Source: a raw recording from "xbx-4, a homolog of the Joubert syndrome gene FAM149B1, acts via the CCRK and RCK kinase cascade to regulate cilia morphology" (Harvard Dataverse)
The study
The authors film GFP-tagged XBX-4, the C. elegans homolog of the Joubert syndrome protein FAM149B1, in sensory cilia of live wild-type worms and dyf-18 mutants (DYF-18 is the worm CCRK kinase). The collection was made for kymographs and particle-velocity measurements. All deposited recordings are included, also those filed as not moving or discarded, so movement should not be assumed here.

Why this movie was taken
It is one of the wild-type recordings of AWA, an olfactory neuron with cilia in the head. Grey is XBX-4::GFP, expressed from a gpa-4-derived AWA promoter (promoter and tag order inferred from the file name). Dendrites and tissue autofluorescence may also appear; no label identifies individual structures. One channel, single plane, full field of 512 x 512 px at 0.133 µm per pixel (about 68 µm wide); 272 frames, 0.262 s apart, 0 to 71.1 s. Each frame averages three raw frames taken 87.5 ms apart. No stimulus is recorded; age, immobilisation and orientation are unknown. Smoothing and gamma were applied, bright spots may clip, and bleaching is uncorrected. The stack was probably motion-aligned, so shifting black borders and whole-image jumps or rotations can be artefacts. Material leaving the focal plane cannot be followed.

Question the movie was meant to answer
Does XBX-4::GFP signal move within AWA cilia of a wild-type worm, and if so, where, in which direction and how fast?

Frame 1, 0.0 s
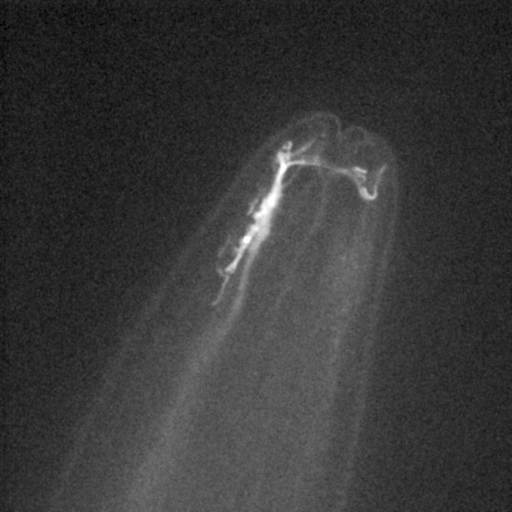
AWA is one of the worm's paired olfactory neurons. It sends a dendrite to the nose, where, in other work, a single cilium divides into as many as 80 fine branches, many containing microtubules, that stay enclosed by the amphid sheath glia and spread into the neighbouring dorsal and ventral lips [PMC3965213]. It detects odours such as diacetyl through ODR-10. Motors carry cargo along ciliary microtubules: kinesin-2 family motors outward and dynein back toward the base. XBX-4::GFP could ride these intraflagellar transport trains, diffuse, or stay anchored. XBX-4 regulates the kinase DYF-18 [PMC9391949], which controls cilium shape, and this wild-type worm supplies the baseline for that comparison.

Here XBX-4 is strongly enriched in an arbor just behind the nose tip, while a much dimmer process, probably the dendrite, rises from behind to meet its swollen rear part. That meeting point is probably near the ciliary base, although overlapping branches hide the exact boundary. From it, a trunk extends forward to a small tuft and a thin branch arching about 11 µm across the head to a hooked end; beaded filaments also trail backward. The far hook could belong to this cilium or to the other AWA. The bright beads may be XBX-4 accumulations, branch junctions or filaments seen end-on. One frame cannot show whether any of this protein moves.

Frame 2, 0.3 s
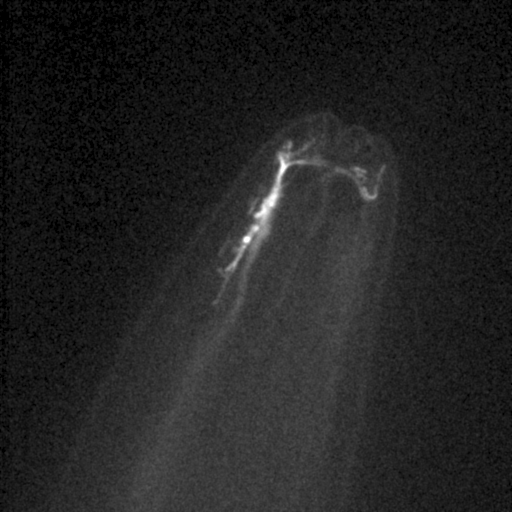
XBX-4 keeps nearly the same distribution in the AWA arbor over this quarter second, and no accumulation visibly travels along a filament. The brightest bead, on the backward-running filament, stays in place to within roughly 0.1 µm, as do the trunk's forward fork and the far hook. This does not rule out transport: at the roughly 1 µm/s typical of intraflagellar transport in other worm cilia, a train would advance only about a quarter of a micrometre between these frames, close to the resolution limit.

Signal roughly halves at once in the cilium, dendrite and tissue, and it also falls in the empty field outside the worm. Bleaching, defocus or XBX-4 leaving the cilium would spare that empty field, so a difference in exposure at the start of recording explains the drop. The arching branch now has a dim gap midway, probably from the same cause. With less haze, the brightest bead clearly lies on a filament beside the dendrite's swollen end rather than on the swelling itself.

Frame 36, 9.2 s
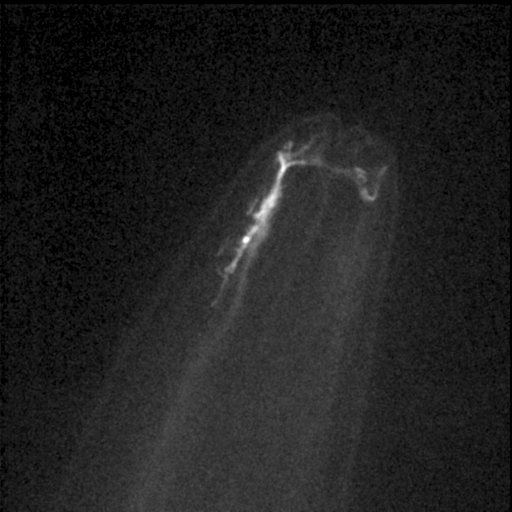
AWA holds its largest XBX-4 accumulation in place over these nine seconds while a smaller moving fraction travels outward through the front of the trunk. Along the last 3 µm before the fork, faint brighter pulses advance from the base side toward the fork at about 0.8 µm/s; some pass the fork into the start of the arch, reaching it at about 3 and 8.5 s. No comparable stream runs the other way. This direction and speed fit XBX-4 riding anterograde intraflagellar transport trains, though the motor is not labelled.

The brightest bead on the backward-running filament stays within about 0.1-0.2 µm of its position relative to the fork. A cargo carried steadily at 1 µm/s would have covered about 9 µm, so this bead is not a train. It is probably XBX-4 anchored at, or slowly exchanging with, a fixed site such as a branch junction or filament tip; a filament seen end-on would look the same.

The smaller bead about 2 µm ahead fades and sharpens without advancing. By 9.2 s the dendrite has dimmed and the nose outline and far hook look different, so a small focus or head-position change is likelier than XBX-4 redistribution there. The arching branch's earlier gap now contains a thin, faint thread, suggesting that the gap was optical rather than a break.

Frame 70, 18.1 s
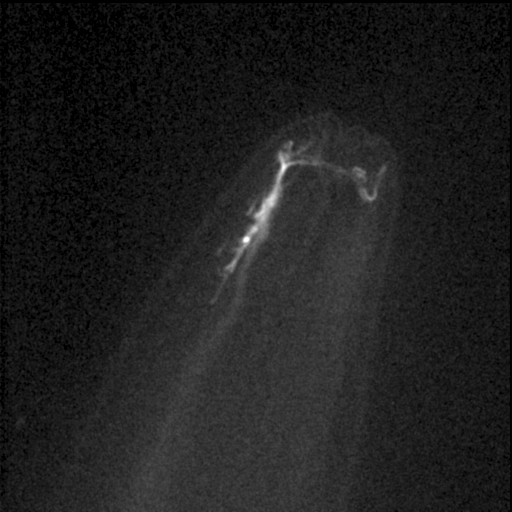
AWA keeps its XBX-4 pattern essentially fixed over these nine seconds, yet a small fraction continues to move outward through the front of the trunk. Faint pulses advance toward the fork at about 0.7 µm/s, and a clear one crosses it at about 13.6 s and runs on into the first part of the arch. No reverse stream of similar strength appears. The cilium therefore seems to hold two XBX-4 populations: a large one held in place or exchanging slowly, and a small one probably carried on anterograde trains.

The brightest bead has now stayed within about 0.1-0.2 µm of its place relative to the trunk's fork for 18 s. The backward filament and the far hook also keep their shape and reach, so the arbor shows no clear growth or retraction.

A forward tuft branch looks shorter and fainter, while a fine loop beside the backward filament comes and goes. The nose outline changes too, so filaments slipping out of focus are likelier than XBX-4 loss. The arching branch stays traceable nearly to the hook, strengthening the case that they form one cilium, though overlap with the other AWA could look similar.

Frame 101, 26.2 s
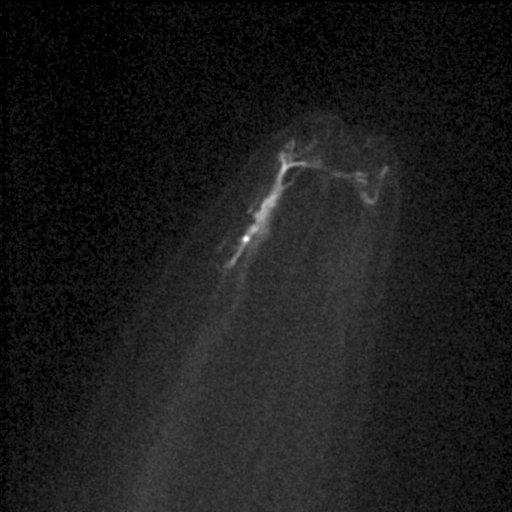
AWA's arbor appears to be tilting slightly through the focal plane, while most of its XBX-4 stays in place and a small fraction keeps moving outward. Faint pulses run along the front of the trunk toward the fork at about 0.85 µm/s, and two cross it at about 24.4 and 25.4 s. The movement can be followed about 3 µm beyond the fork at about 1 µm/s, so the proximal arch shares the trunk's transport tracks and belongs to this cilium. No stream returns at similar strength.

The brightest bead has now held within about 0.1-0.2 µm of its position relative to the trunk's fork for 26 s, which strengthens the case that it is a fixed or slowly exchanging pool.

A fine side filament, about 2 µm long, becomes clearer just behind the fork. Hints of it appeared earlier and came and went, so it probably came into focus rather than grew or filled with XBX-4. Meanwhile, the last few micrometres of the backward filament fade along with the neighbouring dendrite, and the compact loop at the start of the far hook now looks like two prongs. Ciliary retraction at this speed would be surprising, and the changing nose outline also favours a small head or focus shift.

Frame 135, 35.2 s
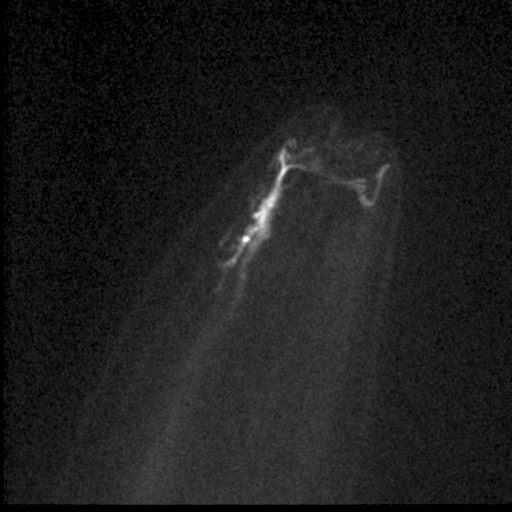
AWA's arbor comes abruptly into a different plane of focus rather than being rebuilt or refilled with XBX-4. At about 29.6 s, within a single quarter second, the trunk's rear half, the dendrite and the fine filaments around the brightest bead sharpen together, while the side filament behind the fork and the first part of the arch dim. At the transport speed seen here a train would cover only about 0.2 µm in that time, so an exchange across more than 10 µm of arbor must be a sudden head or focus shift.

Outward movement resumes after the jump: faint pulses again advance along the front of the trunk toward the fork at about 0.8 µm/s, with no matching return. The same direction and speed in a new focal plane argue that this is transport rather than an effect of focus.

The thin continuation of the backward filament, about 3-4 µm long, and the loop beside it are visible again, supporting the view that their earlier fading was optical rather than retraction. Short side projections also stand out along the trunk, so some of its apparent beads are probably branch stubs or junctions. The brightest bead stays within about 0.4 µm of its place relative to the fork, extending its stability to 35 s.

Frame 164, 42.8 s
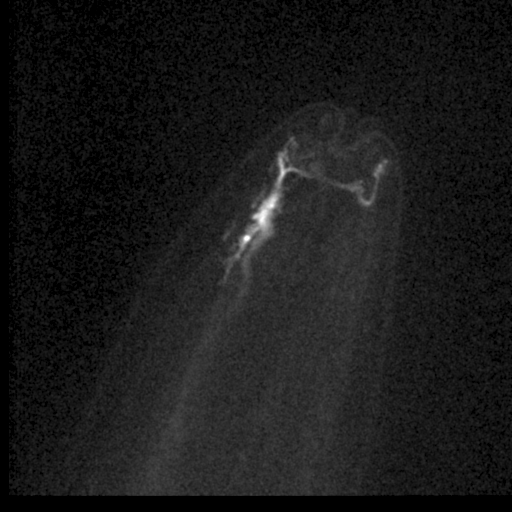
AWA's arbor keeps shifting through focus, while its main XBX-4 pool stays put and the moving fraction continues outward. Faint pulses along the front of the trunk still advance toward the fork at about 0.75-0.8 µm/s, without a detectable return stream. The brightest bead remains at the same site on the backward filament through 42.8 s. Its distance from the fork shortens by about 0.6 µm, which foreshortening or slight tissue compression could explain and which is far too little for a train.

The clearest change is at the far hook, whose thin end begins to thicken from about 36 s and turns bright and beaded at about 37.7-38.5 s. XBX-4 delivery to a branch tip could do this, but the trunk's rear half brightens in a sudden step at about 37.7 s too, and no accumulation can be followed travelling to the hook. The lips of the nose also sharpen, the forward tuft's small loop opens into a V, and the prongs at the hook's start blur together, so focus or tilt is likelier.

The backward filament looks straighter and the loop beside it shrinks to a short streak, again probably a change of plane rather than remodelling.

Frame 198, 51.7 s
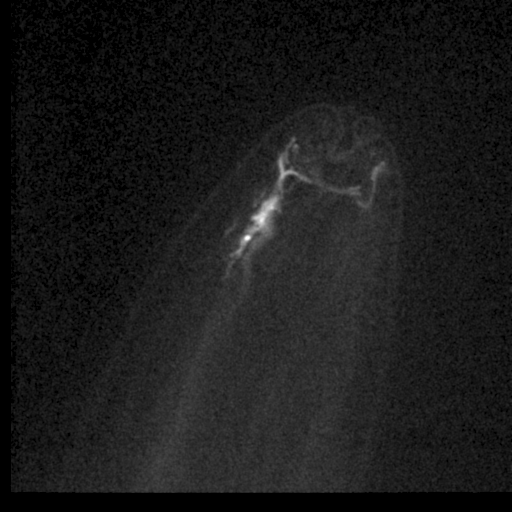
AWA's arching branch comes into better focus while its main XBX-4 pool stays in place. From about 47 s the formerly dim middle of the arch becomes a smooth, nearly continuous thread out to the hook's start, where two prongs separate again. Outward pulses remain traceable along the front of the trunk early in this interval and more weakly, at about 0.9 µm/s, in the first few micrometres of the arch later. No front travels on into the middle of the arch, however. The trunk just behind the fork, the hook's bend and the backward filament fade at the same time, so a further slight tilt explains the arch's overall brightening better than XBX-4 filling it. The side filament behind the fork also becomes easier to see again from about 47 s, which fits the same change of plane.

The hook's end, recently beaded, is smoother again by 51.7 s, which weakens the idea of lasting XBX-4 delivery there. The clearer arch confirms that its gap was optical, but the faint join at the prongs leaves open whether the hook belongs to the other AWA.

The brightest bead keeps its site on the backward filament. Its distance from the fork shortens by about 0.3 µm, again probably foreshortening or compression.

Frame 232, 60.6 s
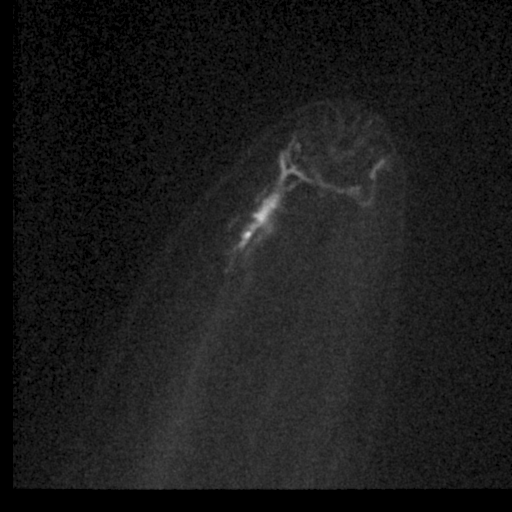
AWA keeps its XBX-4 at the same sites while the arbor tilts through focus again. The fine side filament just behind the fork, faint after about 30 s and clearer since about 47 s, is distinct by 60.6 s at its earlier site and with similar reach. Its gradual return supports a lasting branch going in and out of focus rather than one growing, retracting or being refilled with XBX-4.

The brightest bead stays within about 0.3 µm of its place relative to the fork but looks dimmer and less sharp, especially from about 54 s. XBX-4 could be leaving it, but the backward filament and nearby dendrite blur too, so defocus is likelier, with bleaching contributing. The folds around the mouth also change, which fits slight head movement.

The arch remains continuous, and its far end now seems to run into the hook's bend. This modestly favours one cilium, though overlap with the other AWA remains possible. The outward pulses seen earlier along the front of the trunk can no longer be followed after about 54 s. The trunk is blurred over this time, so this is a loss of visibility and not evidence that transport stopped.

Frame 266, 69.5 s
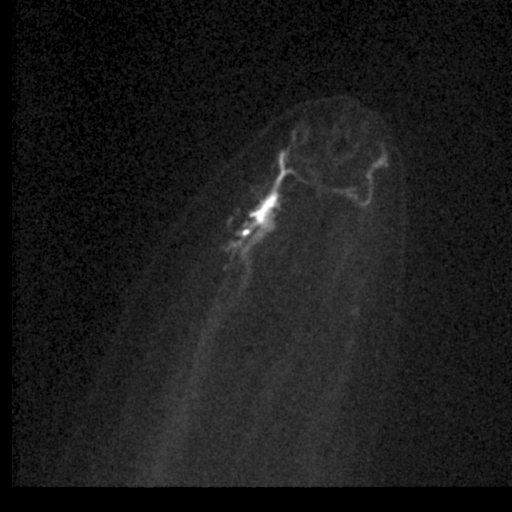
AWA's arbor returns to a plane that resolves its rear half, while its main XBX-4 pool still shows no directed movement. Between about 66.5 and 68 s the trunk, brightest bead, rear filaments and dendrite sharpen and brighten together, while the fork's side filament disappears and the first part of the arch thins. A head or focus shift explains this exchange better than a burst of XBX-4 delivery. The bead's recovery also shows that its recent dimming was mostly defocus, not XBX-4 loss. It remains within about 0.5 µm of its place relative to the fork, with foreshortening or compression probably accounting for the difference.

The dendrite now curves distinctly into the swelling beside the rear filaments, supporting a ciliary base there. A faint process also appears behind the hook's bend; if it is the other AWA's dendrite, it weakens my earlier preference for one cilium, although the arch still approaches the hook. Outward pulses cannot be resolved in the front of the trunk, which is out of focus until about 66.5 s, and the few sharp seconds that follow are too short to test for them.

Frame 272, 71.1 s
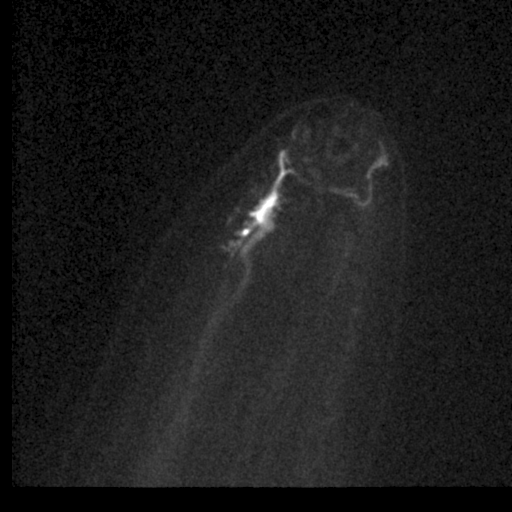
AWA ends the recording with its main XBX-4 pool still in place. The brightest bead holds its distance from the trunk's fork to within about 0.1 µm over this 1.6 s, whereas a train moving at 1 µm/s would have covered about 1.6 µm. No accumulation can be traced along the arch or rear filaments, but this stretch is too short to show the faint outward pulses seen earlier at the front of the trunk.

The arch's middle, the tuft's fine forward extension and the loop beside the rear filaments are fainter by 71.1 s, while the dendrite's bend stays distinct. This again fits slight defocus better than XBX-4 loss. The arch's join to the hook remains unsettled.

Across 71 s, the visible evidence favours two XBX-4 populations in AWA. Most of it is anchored or exchanging slowly along the filaments. A small fraction, seen clearly during about the first 46 s, moves outward at about 0.8 µm/s through the front of the trunk and into the first part of the arch, as expected for cargo on anterograde trains. Neither the rear trunk, where overlapping bright branches would hide such trains, nor the far arch and hook gives a dependable direction.

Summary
AWA smells through a branched cilium whose maintenance depends on motors carrying cargo along microtubules; XBX-4 might ride those trains, diffuse or be anchored. This movie shows two populations. Most XBX-4 stays at fixed sites in the arbor over the probable dendrite: the brightest bead shows no train-like travel from 0 to 71 s. A small fraction moves outward: faint pulses run along the front third of the trunk toward the fork at about 0.8 µm/s and on into the first 3 µm or so of the arch, clearest from 0.5 to 46 s. The bead's distance from the fork falls from about 11.2 to 9.6 µm, mostly after 30 s; the rear arbor shortens with it and the dendrite bends, so tissue compression or tilt is likelier than transport. At 29.6 s, 37.7 s and 66.5-68 s the rear arbor suddenly sharpens or brightens, and at the first and last the side filament and early arch fade as it does. The side filament is clear again by about 47-60 s before fading in the last shift. These exchanges fit changing focus better than growth, retraction or XBX-4 redistribution. Signal halves after the first frame even outside the worm, an exposure change; the slower later dimming combines bleaching and focus.

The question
Yes, part of the XBX-4 signal moves. It moves in the front 3 µm of the trunk and the first few micrometres of the arch, outward from the ciliary base. The trunk speed is about 0.8 µm/s (0.7-0.85 in separate stretches between 0.5 and 45 s), with about 1 µm/s measured across the fork. Pulses are roughly 10% brighter than their surroundings, and lines through neighbouring tissue show no such stream. No return movement was detected; one of about 10% contrast should have been visible in the first 30 s, but a weaker one could be missed. The speed is somewhat above the roughly 0.5 µm/s reported for kinesin-II in other worm chemosensory neurons [PMC7018031] and fits anterograde intraflagellar transport, though no motor is labelled. The bright, overlapping rear trunk, the middle arch and the hook give no dependable direction. After about 54 s defocus hides the trunk, so the movie cannot say whether transport continued. The beads do not move as trains, and the bead's slow 1.5 µm approach to the fork should not count as transport.

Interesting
1. The dendrite is gently curved at 0.0 s but sharply bent by 71.1 s, as the bead-to-fork distance shortens by about 14%. The bending favours real compression of AWA, perhaps by head muscle, over tilt alone; moderate confidence in shortening, low in cause. Fast volumetric imaging with a membrane marker, with and without muscle paralysis, would separate them.

2. XBX-4 remains strongest in the rear trunk, while its movement is visible only in the dimmer front trunk and early arch. A retained pool near the base may feed the trains, or overlapping filaments may simply mask transport there. Moderate confidence in the pattern, low in its meaning. Photobleaching the rear trunk and the bead, and imaging XBX-4 with an intraflagellar transport marker, would tell.

3. Transport continues from the trunk into the proximal arch, so that part belongs to this AWA. The arch nearly meets the hook, yet a faint process lies behind the hook at 71.1 s. The left and right AWA cilia may approach or touch there; low confidence, because a single cilium could span the gap, and AWA branches are known to spread into neighbouring lips [PMC3965213]. Labelling each AWA separately, or serial-section electron microscopy, would tell.

